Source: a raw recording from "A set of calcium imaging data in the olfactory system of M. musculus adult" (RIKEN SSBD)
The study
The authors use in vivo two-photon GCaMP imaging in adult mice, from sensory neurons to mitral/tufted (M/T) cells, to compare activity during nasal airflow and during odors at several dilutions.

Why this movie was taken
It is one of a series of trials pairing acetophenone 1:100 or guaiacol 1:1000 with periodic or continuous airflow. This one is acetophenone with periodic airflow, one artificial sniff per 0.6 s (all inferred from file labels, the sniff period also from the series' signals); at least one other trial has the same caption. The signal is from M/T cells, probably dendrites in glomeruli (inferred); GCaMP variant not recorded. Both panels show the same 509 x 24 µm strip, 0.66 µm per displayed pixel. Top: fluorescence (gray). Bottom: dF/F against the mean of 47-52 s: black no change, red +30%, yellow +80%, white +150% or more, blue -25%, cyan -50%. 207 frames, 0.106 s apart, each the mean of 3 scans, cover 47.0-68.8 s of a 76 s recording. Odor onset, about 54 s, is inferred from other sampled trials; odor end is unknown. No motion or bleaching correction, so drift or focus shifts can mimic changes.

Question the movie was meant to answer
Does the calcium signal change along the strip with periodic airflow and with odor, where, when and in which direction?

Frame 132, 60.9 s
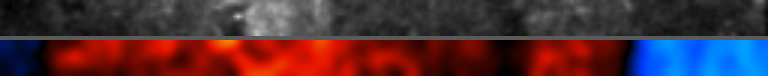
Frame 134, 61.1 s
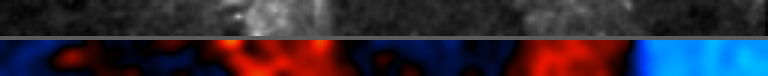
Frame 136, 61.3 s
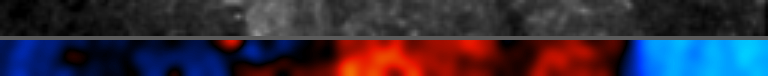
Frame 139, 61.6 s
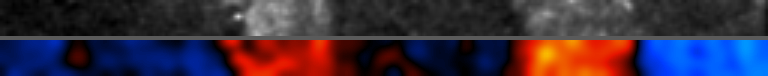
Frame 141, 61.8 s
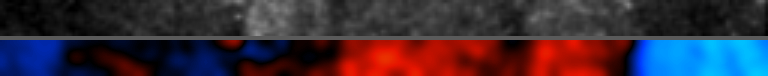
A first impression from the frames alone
The end tuft loses its airflow response right after odor and recovers over several sniffs on its old phase. Seen: after odor peaks near 50%, the tuft misses the beat at about 60.9 s and sits 35-45% below baseline, deeper than any pre-odor trough. It answers weakly at 61.5 and 62.0 s and is back by about 63.8 s, while the second glomerulus keeps cycling. Inference: a few seconds of odor may leave a glomerulus temporarily unresponsive to mechanical input, through sensory-neuron refractoriness or depletion, presynaptic inhibition or local inhibition. The depth also suggests that much of its baseline fluorescence reflects ongoing airflow-driven calcium.

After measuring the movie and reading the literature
A glomerulus skips sniffs just after an odor
After about six seconds of odor, one spot in a mouse's olfactory bulb that normally lights up with every artificial sniff misses the next one completely, answers the second weakly and is almost normal by the third, while two neighboring spots keep following the sniffs on time.

The cause is untested: there is no blank-valve trial, airflow trace or sensory-terminal recording. What is seen is one glomerulus, in 2 of 2 acetophenone trials with pulsed air.

Plain air puffed into the nose every 0.6 s makes the tuft at the strip's end brighten on each puff. Acetophenone, on from about 54.7 to 60.5 s, raises its peaks from about +0.28 to +0.5. On the next cycle it does not rise at all (0.00 against 0.545±0.038), then rises 0.19, 0.47 and 0.57; the replicate gives 0.00, 0.23, 0.47 and 0.58. It returns within 18 ms of its old phase. Movement and frame averaging cannot produce this. The trough is no deeper than uninterrupted calcium decay would give.

The air pulses probably did not stop: g4 keeps its full rhythm and g2 about half to two thirds in both trials. The left edge and g1 also weaken, so the loss is not exclusive to the end tuft. The third glomerulus oscillates more strongly but almost in antiphase to before, so it is poor evidence about plain air. Under continuous flow the end tuft dips below baseline after acetophenone in 2 of 2 trials, with smaller dips in the left edge and g3 in one of them.

Guaiacol gives a longer silence. With pulsed air (136) the tuft stops answering soon after odor onset and recovers over about six cycles from 64 s, to full size. With continuous flow (133) one strong transient is followed by a fall below baseline while odor is on. Under guaiacol g4 is silenced too (0.10x), while g1 and g3 cycle off their old phase.

I favor brief adaptation or block in the sensory neurons, whose transduction is thought to serve both odor and airflow (established knowledge; its role here is inferred). Bulbar inhibition is the main rival, since g4 turns on as the end tuft turns off. Odor drive alone fails as a rule, because g3 was driven harder and was not silenced. Much of the tuft's baseline signal is indeed airflow-driven: it is twice as bright with pulsed as with continuous air.

The nearest paper opened, PMC13066794, reports suppression of odor-excited M/T glomeruli after odor. PMC8059884 and PMC4585128 favor reduced input. What remains is the sniff-by-sniff loss and on-phase return of an airflow response in one glomerulus. The likely source, Iwata et al. 2017, could not be read and may plot it. A repeated observation, and a new case of a known kind.

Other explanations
1. Bulbar inhibition (lateral, GABA-B presynaptic, granule or periglomerular), about 33%. For: g4 rises as the end tuft goes silent, 2 of 2; PMC13066794 argues sensory inhibition alone is unlikely to explain post-odor suppression. Against: g4 stays high to 68 s while the end tuft recovers by 62.7 s; PMC8059884 found M/T suppression nearly always mirrored in glutamate input; no active suppression needed for the depth. Not excluded.
2. Weak or missed sniff at valve switch, about 6%. For: no airflow trace; left, g1 and g2 also weaken. Against: g4 is unreduced, g2 cycles on time, the guaiacol silence starts with odor on and lasts about 8 s.
3. Valve-related flow or pressure change affecting mainly this glomerulus, about 8%. For: the continuous-flow dip could also be this. Against: odor dependence. Needs a blank valve.
4. Motion, focus, bleaching, averaging or display, about 1%. Against: checks.
5. Residual acetophenone as receptor antagonist, about 2%. Against: it excites this tuft.

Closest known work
NEAREST OPENED: PMC13066794 (passages): awake mouse M/T glomeruli, 5 s odors including acetophenone; ON glomeruli suppressed after offset, OFF glomeruli activated. Same: end tuft suppressed, g4 activated. Left as new: the sniff-by-sniff loss of an airflow-locked response and its on-phase return, in one glomerulus, 2 of 2 trials.
PMC8059884 (opened): M/T suppression usually accompanies lower glutamate input; lists OSN adaptation, receptor-level inhibition or less external-tufted drive. Differs: mostly during odor.
PMC4585128 (opened): after 30 s odor M/T glomerular odor responses fall for minutes, of peripheral origin. Differs: odor responses, minutes.
PMC3578271 (opened): ON, OFF and INHIBITED juxtaglomerular cells.
PMC13116878 (opened): airflow-driven basal glomerular activity.
PMC7193499 (could not be opened; abstract): depolarization-induced silencing of receptor neurons, a possible mechanism.
Iwata 2017, Grosmaitre 2007, Connelly 2015, Patterson 2013: not available.

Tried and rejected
Missed air pulse: made unlikely by g2 and g4, not by g3, whose post-odor cycling is off phase. Depth as extra suppression: not needed; iterated decay forecasts a deeper trough than seen. 'Any strongly driven glomerulus goes silent': rejected by g3. 'Odor resets amplitude, not timing' as a general rule: rejected, since g1 and g3 shift phase. Drift or focus: rejected. Three-scan averaging hiding a beat: rejected. The 47.0-68.8 s excerpt covers onset, offset and recovery; later events are unseen. A free period fit on g2 in 136 gave 0.608 s, wrong because its waveform changes; phases were refitted at 0.5998 s. Gray-panel dF/F overstates changes (black level subtracted), so dF/F comes from the inverted color panel. Correction to my first version: the 0.03 agreement is one-step only, and the continuous trials show a dip, not a lost airflow response.

